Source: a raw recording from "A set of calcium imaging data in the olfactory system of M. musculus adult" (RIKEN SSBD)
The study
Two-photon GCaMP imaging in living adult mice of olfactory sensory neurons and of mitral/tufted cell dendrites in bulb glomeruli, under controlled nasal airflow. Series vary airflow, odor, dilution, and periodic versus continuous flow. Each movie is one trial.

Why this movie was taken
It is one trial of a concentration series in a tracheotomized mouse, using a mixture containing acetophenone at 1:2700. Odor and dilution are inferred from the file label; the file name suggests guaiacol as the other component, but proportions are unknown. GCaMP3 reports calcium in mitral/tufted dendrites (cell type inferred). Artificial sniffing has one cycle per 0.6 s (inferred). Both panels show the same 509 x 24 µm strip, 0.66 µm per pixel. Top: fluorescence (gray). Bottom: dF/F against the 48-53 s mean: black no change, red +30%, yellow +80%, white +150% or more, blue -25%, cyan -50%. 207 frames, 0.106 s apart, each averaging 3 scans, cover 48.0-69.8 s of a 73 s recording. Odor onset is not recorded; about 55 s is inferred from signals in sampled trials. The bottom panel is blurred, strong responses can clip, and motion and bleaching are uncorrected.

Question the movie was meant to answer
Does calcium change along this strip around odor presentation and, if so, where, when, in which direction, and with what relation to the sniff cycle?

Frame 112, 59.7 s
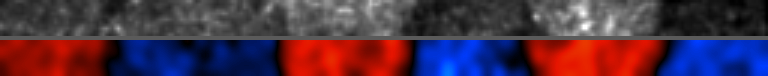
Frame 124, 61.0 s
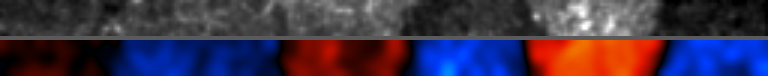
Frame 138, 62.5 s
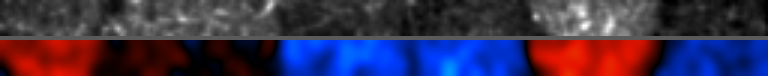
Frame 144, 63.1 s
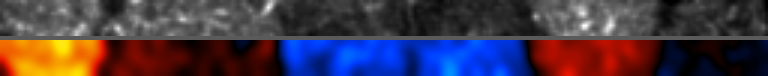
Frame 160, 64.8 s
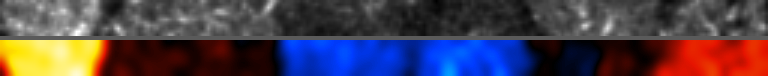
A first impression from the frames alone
One glomerulus shuts off within about one sniff, and both end glomeruli are re-excited within the next two seconds. Seen: the middle glomerulus's calcium falls from about +15% at 61.0 s to below rest by 61.5 s and about -24% by 62.5 s. The leading tuft jumps up at 62.5 s and climbs with each sniff, and the far end rises in step with it. The two ends start from different states, one near baseline and one near -20%, so a shared external cause such as odor offset is likelier than independent recoveries. Established: sensory neurons held by strong odor can adapt or enter depolarization block. Inference: falling concentration could let them fire again while a glomerulus needing more odor loses drive. Circuit disinhibition or a change in airflow is an alternative. Odor timing is not recorded.

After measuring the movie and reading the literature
One glomerulus stops, two restart, perhaps at odor offset
About six seconds after an odor response begins, one unit of a mouse's olfactory bulb stops within about one artificial sniff, and about a second later two units that had gone quiet during the odor start responding with each sniff again, most likely because the odor has ended, although odor timing was not recorded.

Mitral and tufted cells in each glomerulus relay one receptor type. Before odor, the glomeruli in this strip rise and fall weakly with the 0.6 s artificial sniff. At 55.1 s odor drives most of them; the end glomeruli A and F and their neighbour D burst and then collapse, whereas the middle one, C, follows every sniff.

What decides the cause is missing: no odor sensor, blank trial or second pulse length. Seen is only the following. C stops in about one sniff in 3 of 3 movies, with a step of 0.65-0.69 against a pre-odor maximum of 0.05, and loses even its pre-odor rhythm. A then climbs above baseline in 3 of 3 and F in 2 of 3; they start in the same sniff in 2 of 3. All three movies appear to be one mouse and field. Averaging three scans per frame limits timing to 0.1 s but cannot make neighbouring glomeruli step in opposite directions; drift, saturation and duplication do not explain it.

Odor offset is the likeliest trigger, about 80%. C's response lasts 5.90, 5.90 and 5.98 s, while with guaiacol the early bursts of A, D and F shorten by 21-31%. Against this, D and F are just as constant between the two acetophenone doses, so the argument rests on one guaiacol trial, and B's suppression lasts 6.56, 5.91 and 7.45 s rather than a fixed time.

The cause of the return is open. Recovery of blocked or adapted sensory neurons fits burst, collapse and return, and slightly faster recovery at lower dose. It does not explain why first return falls in the same frame at both doses, why D never returns (0 of 3), or why A was still above baseline late in the pulse in 2 of 3. Disinhibition fits a hand-off among C, E, A and F in 2 of 3 movies but not with guaiacol. Residual odor remains possible.

This is a case of a known kind. The nearest paper read, PMC13066794, reports second-long offset responses of M/T glomeruli, opposed to onset responses; PMC3578271 ties offset responses of other bulb neurons to pulse length. What is left as new is small: the same glomeruli exceeding baseline at onset and late, sniff by sniff and within about 22 degrees of pre-odor phase. The likely source paper could not be read, so it may already plot these traces.

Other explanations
1. Circuit disinhibition or rebound causes the return (about 30%). For: E rises as C falls and falls as A and F rise in 2 of 3 movies. Against: in the guaiacol trial E declines smoothly, with no hand-off; the return is graded and sniff-locked. PMC8059884 found suppressive M/T calcium responses nearly always matched by suppressed glutamate input, favouring the periphery for the silence.

2. Residual low-concentration odor drives A and F, without prior block (about 20%; overlaps the main reading). For: late modulation exceeds pre-odor (A 0.75 vs 0.12; F 0.43 vs 0.22) for over 7 s. Mixed: late minus pre-odor phase is +2, +14, -9 deg (A) and +10, +16, -22 deg (F) in the three movies, whereas odor moved C by -67 to -77 deg and E by about +105 to +120 deg. Closeness to airflow phase is thus seen but not exact, and odor need not shift every glomerulus.

3. Intrinsic time course independent of offset (about 15%). For: D and F collapse with fixed duration at both acetophenone doses while odor presumably continues, so a stereotyped duration is not unique to offset. Against: C's duration barely changes with guaiacol and it fires every sniff until an abrupt stop.

4. Airflow change (under 5%). Against: the 1.67 Hz rhythm persists and B's phase stays within 190-203 deg.

5. Motion, focus, bleaching, saturation or splicing (under 2%): neighbours change oppositely across sharp borders.

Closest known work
NEAREST: PMC13066794 (passages read): M/T dendrites in glomeruli of Thy1-GCaMP6f mice; OFF responses distinct from and anticorrelated with ON, lasting seconds; acetophenone among the odors. Same: post-odor excitation and post-odor suppression of ON glomeruli (C; B inverted). Different and left as new: A (3 of 3) and F (2 of 3) go above baseline at both ON and OFF, resolved sniff by sniff, with mixtures, which that paper lists as untested. Our ON/OFF correlation is positive (0.86, 0.87, 0.61) but over only six glomeruli dominated by A, so it does not contradict theirs.

PMC3578271 (passages read): OFF responses of juxtaglomerular neurons, tied to offset by varying pulse length, the test missing here. Different cells.

PMC7198493 (passages read): OMP-knockout sensory neurons burst, fall silent by depolarization, recover. Supports plausibility only; heterozygous controls were not silenced.

PMC8059884 (passages read): M/T suppression mostly matches reduced glutamate input. No post-offset return in passages read.

PMC6397952 (passages read): M/T cells signalling concentration decrements; spikes, related in kind.

PMC8578712, PMC5719977, PMC5890244, PMC7073388, PMC7335155 (keyword passages only): no matching result in what was returned.

Patterson et al. 2013 (odor afterimage): remembered lead, not found by search 15; cited in PMC8059884.

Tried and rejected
Specificity of C's duration, run after the first draft: partly against me. D and F durations are equally constant across the two doses, B's suppression is not fixed, and only the guaiacol trial separates C from the others. Reading A as silent between bouts: rejected for 2 of 3 movies. B always recovering before the ends: rejected with guaiacol (half-recovery 63.18 s, after A's return begins). The ends returning in step as a rule: rejected (2 of 3). Concentration threshold setting the return time: no shift of the first frame with 3-fold dilution.

Processing: each frame averages three scans, so differences under about 0.1 s mean nothing, but averaging or the 4 um blur cannot create abrupt opposite steps in neighbours. The dF/F baseline of 48-53 s sets sign and size, not timing. The excerpt ends at 69.8 s, so final recovery of D and F is unseen. The strip is a single plane. Slow GCaMP3 decay could lengthen C's fall and mask brief silence in A.

Motion and duplication: registration and texture show no shift that explains it, except that registration failed near 55.5-56 s in two movies; no shared frames, residual noise correlation 0.13. Exact decoding of the colour panel was not done.

